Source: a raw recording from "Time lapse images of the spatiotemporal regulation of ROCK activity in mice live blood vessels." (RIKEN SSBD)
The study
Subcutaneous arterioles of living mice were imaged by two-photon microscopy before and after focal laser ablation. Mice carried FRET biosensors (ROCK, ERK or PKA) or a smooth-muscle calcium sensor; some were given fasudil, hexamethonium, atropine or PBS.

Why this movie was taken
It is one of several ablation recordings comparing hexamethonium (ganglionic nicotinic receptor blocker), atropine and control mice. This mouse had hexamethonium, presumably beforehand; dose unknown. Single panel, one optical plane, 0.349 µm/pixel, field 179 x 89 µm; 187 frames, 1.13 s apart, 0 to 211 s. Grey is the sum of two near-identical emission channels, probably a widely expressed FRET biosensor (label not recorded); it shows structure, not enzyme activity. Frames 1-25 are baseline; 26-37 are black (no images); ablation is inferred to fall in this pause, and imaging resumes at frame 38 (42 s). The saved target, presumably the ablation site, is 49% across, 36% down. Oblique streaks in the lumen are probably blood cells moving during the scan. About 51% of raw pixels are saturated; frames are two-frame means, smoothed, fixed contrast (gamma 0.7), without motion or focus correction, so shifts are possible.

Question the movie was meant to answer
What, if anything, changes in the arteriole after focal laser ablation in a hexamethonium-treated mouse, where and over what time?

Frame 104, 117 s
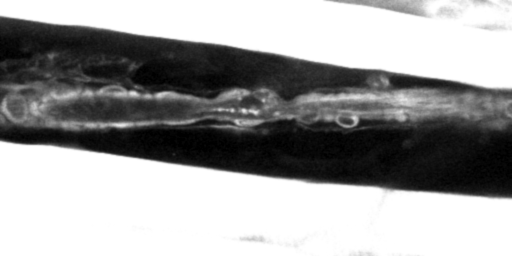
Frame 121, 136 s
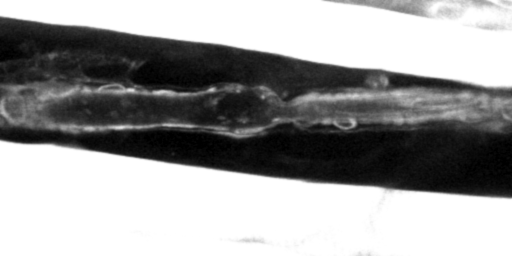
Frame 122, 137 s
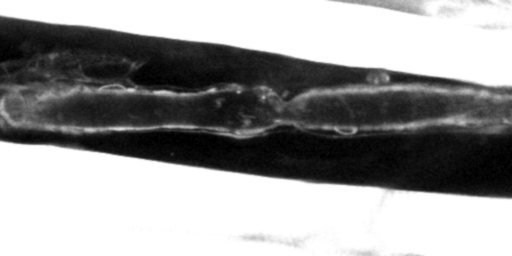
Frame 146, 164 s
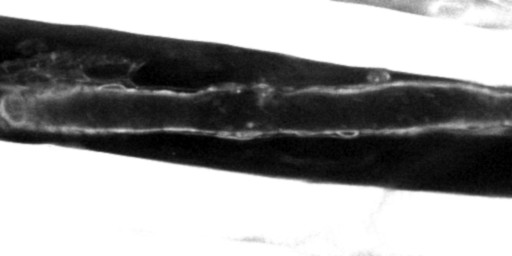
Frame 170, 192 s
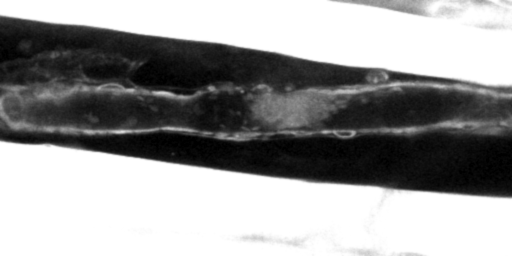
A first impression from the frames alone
Platelet-like bodies pass the open wound for about 20 s without building a plug, then a mass appears within seconds once flow has probably sped up. Frames: from 138 s to about 155 s small bodies creep past the wound at 1-4 µm/s, and only small tethered tufts are present. By about 162 s particles can no longer be tracked. Between 168 and 175 s a mass with streamwise fingers fills about half the lumen. Contact with injured wall therefore did not suffice for rapid growth. Established: fast arterial platelet capture depends on shear and von Willebrand factor, and on delivery. Inference: the return of flow may have acted as a switch. A delay for agonist build-up, or arrival of a preformed aggregate, could give the same order.

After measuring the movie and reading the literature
A clot grew about when blood flow returned
In one of six recordings of laser-injured small arteries, a vessel that had clamped shut first let blood creep back with little clotting, and then a large clot built up over seconds at about the time faster flow seemed to return; whether the flow caused it was not tested.

What cannot be settled comes first: the bodies are unlabelled, flow speed was not measured, and no recording holds flow slow or blocks platelet adhesion. Cause is untested.

The event is seen in one of six movies. The clamped arteriole opened fully at 137 s (frame 122). Small bodies, probably platelets, then crept downstream at 1.2, 1.5 and 2.8 um/s, well directed compared with a frame-shuffled null. From about 154 s they could no longer be followed, yet they were not streaked, so the creeping phase was shorter than the first reader said. A wall tuft grew slightly (38 to about 50 um2), stalled, then climbed from 165 s. The mass went from 41 to 202 um2 between 168.7 and 174.5 s and more slowly to 320 um2. Drift was nil.

Was this when flow returned? Downstream texture reached its baseline level at 163-165 s and streaks reappeared. But upstream texture rose again just as growth began, downstream texture had already dropped at 156 s, and fewer bodies or two-frame averaging could lower it too. The coincidence is loose, within about 10 s.

That contact with the wound did not suffice is not shown. At 1-3 um/s such a vessel carries under one platelet per second on a usual mouse count, and the mass needs hundreds (inference; valid only to about 152 s). The crowd of bodies at frames 136-143 that mostly passed uncaptured is the best hint of something more.

Across movies a mass formed in the lumen in four of six. In control 1a and hexamethonium 7c it grew from the first imaged frames, but went on growing while the vessel constricted and streaks faded. After reopening with streaks a mass followed in two of three: here and in atropine 3c, where it waited about 20 s despite streaks; in control 2a none came, perhaps because that wound was already sealed. Hexamethonium 6b reopened slowly and made no plug-sized mass.

I keep delivery-limited growth as the leading but unproven reading (45%), then activation lag (30%), aggregate arrival (12%), shear switch (10%) and imaging effects (3%). Averaging and a single plane can blur bodies or hide early growth, but cannot produce a mass that persists for 40 s. The nearest opened paper, PMC5137878, already states that deposition rises with shear by transport and activation; PMC4627739 models the torch-like shape. What remains is one in vivo example after spasm. The source paper was not found.

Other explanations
1. Activation/agonist lag after reopening, about 30%. For: atropine 3c reopens at about 108 s, streaks at frames 87 and 92, tuft box stays at 45-64 um2 to about 128 s, then 73 at 129 s and 103 at 139 s; lag there about 20 s, here about 28-31 s. The unequal vessels and partial wall signal in the box weaken the comparison. Against: masses in 1a and 7c are already present or growing at first imaging, although the wait from ablation is unknown.
2. Shear switch (VWF-GPIb), about 10%. Same timing as delivery, not separable. Against sufficiency: control 2a, though its wound may have been sealed from outside. Against need for sustained fast flow: control 1a frames 41-47 (by eye).
3. Preformed aggregate, about 12% as main cause. For: diffuse clumps downstream at frames 148-151 and a second piece at x about 310 from frame 151 joining the mass; free aggregates in atropine 3c. Against: the core extends from the wall tuft over successive frames.
4. Imaging effect, about 3%. Two-frame averaging and smoothing blur fast bodies, so 'bodies vanish at 163 s' could partly come from averaging, and one optical plane may hide earlier growth above or below it. They cannot make a stable mass that stays for 40 s with sharp walls and no drift.

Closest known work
PMC5137878 (passages opened), nearest: review stating that platelet deposition rises with shear through both transport and activation. Same: growth tied to flow. Differs: mainly perfusion chambers, no closure and reopening.
PMC4627739 (passages opened): arteriolar thrombus growth model giving torch-like, flow-drawn shapes. Differs: a model, no stalled phase.
PMC3806794 (abstract only): platelet supply by wall streams at a micro-stenosis; microfluidic.
PMC5240924 (abstract only): shear-dependent thrombus model; no stop and return of flow.
Left as new: one live example of a mass appearing as flow resumes after injury-induced spasm. None of the titles and abstracts returned describes this, but the search was short.

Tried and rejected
Wall-to-wall width failed where mass and wall overlapped. A first lumen polygon included the bottom wall, areas discarded. High-threshold body counts too low for delivery rates. Frame-to-frame correlation is dominated by wall edges in the first boxes; in the better boxes downstream r was high, about 0.7-0.9, at 165-190 s, also at baseline, so it reads fixed structure, not speed, and was dropped. Texture angles gave no velocity. Tracking in atropine 3c did not beat its shuffled null; its flow is judged by eye. Control 1a area jump at frame 49 is a threshold merge and its box includes wall; growth read from images.

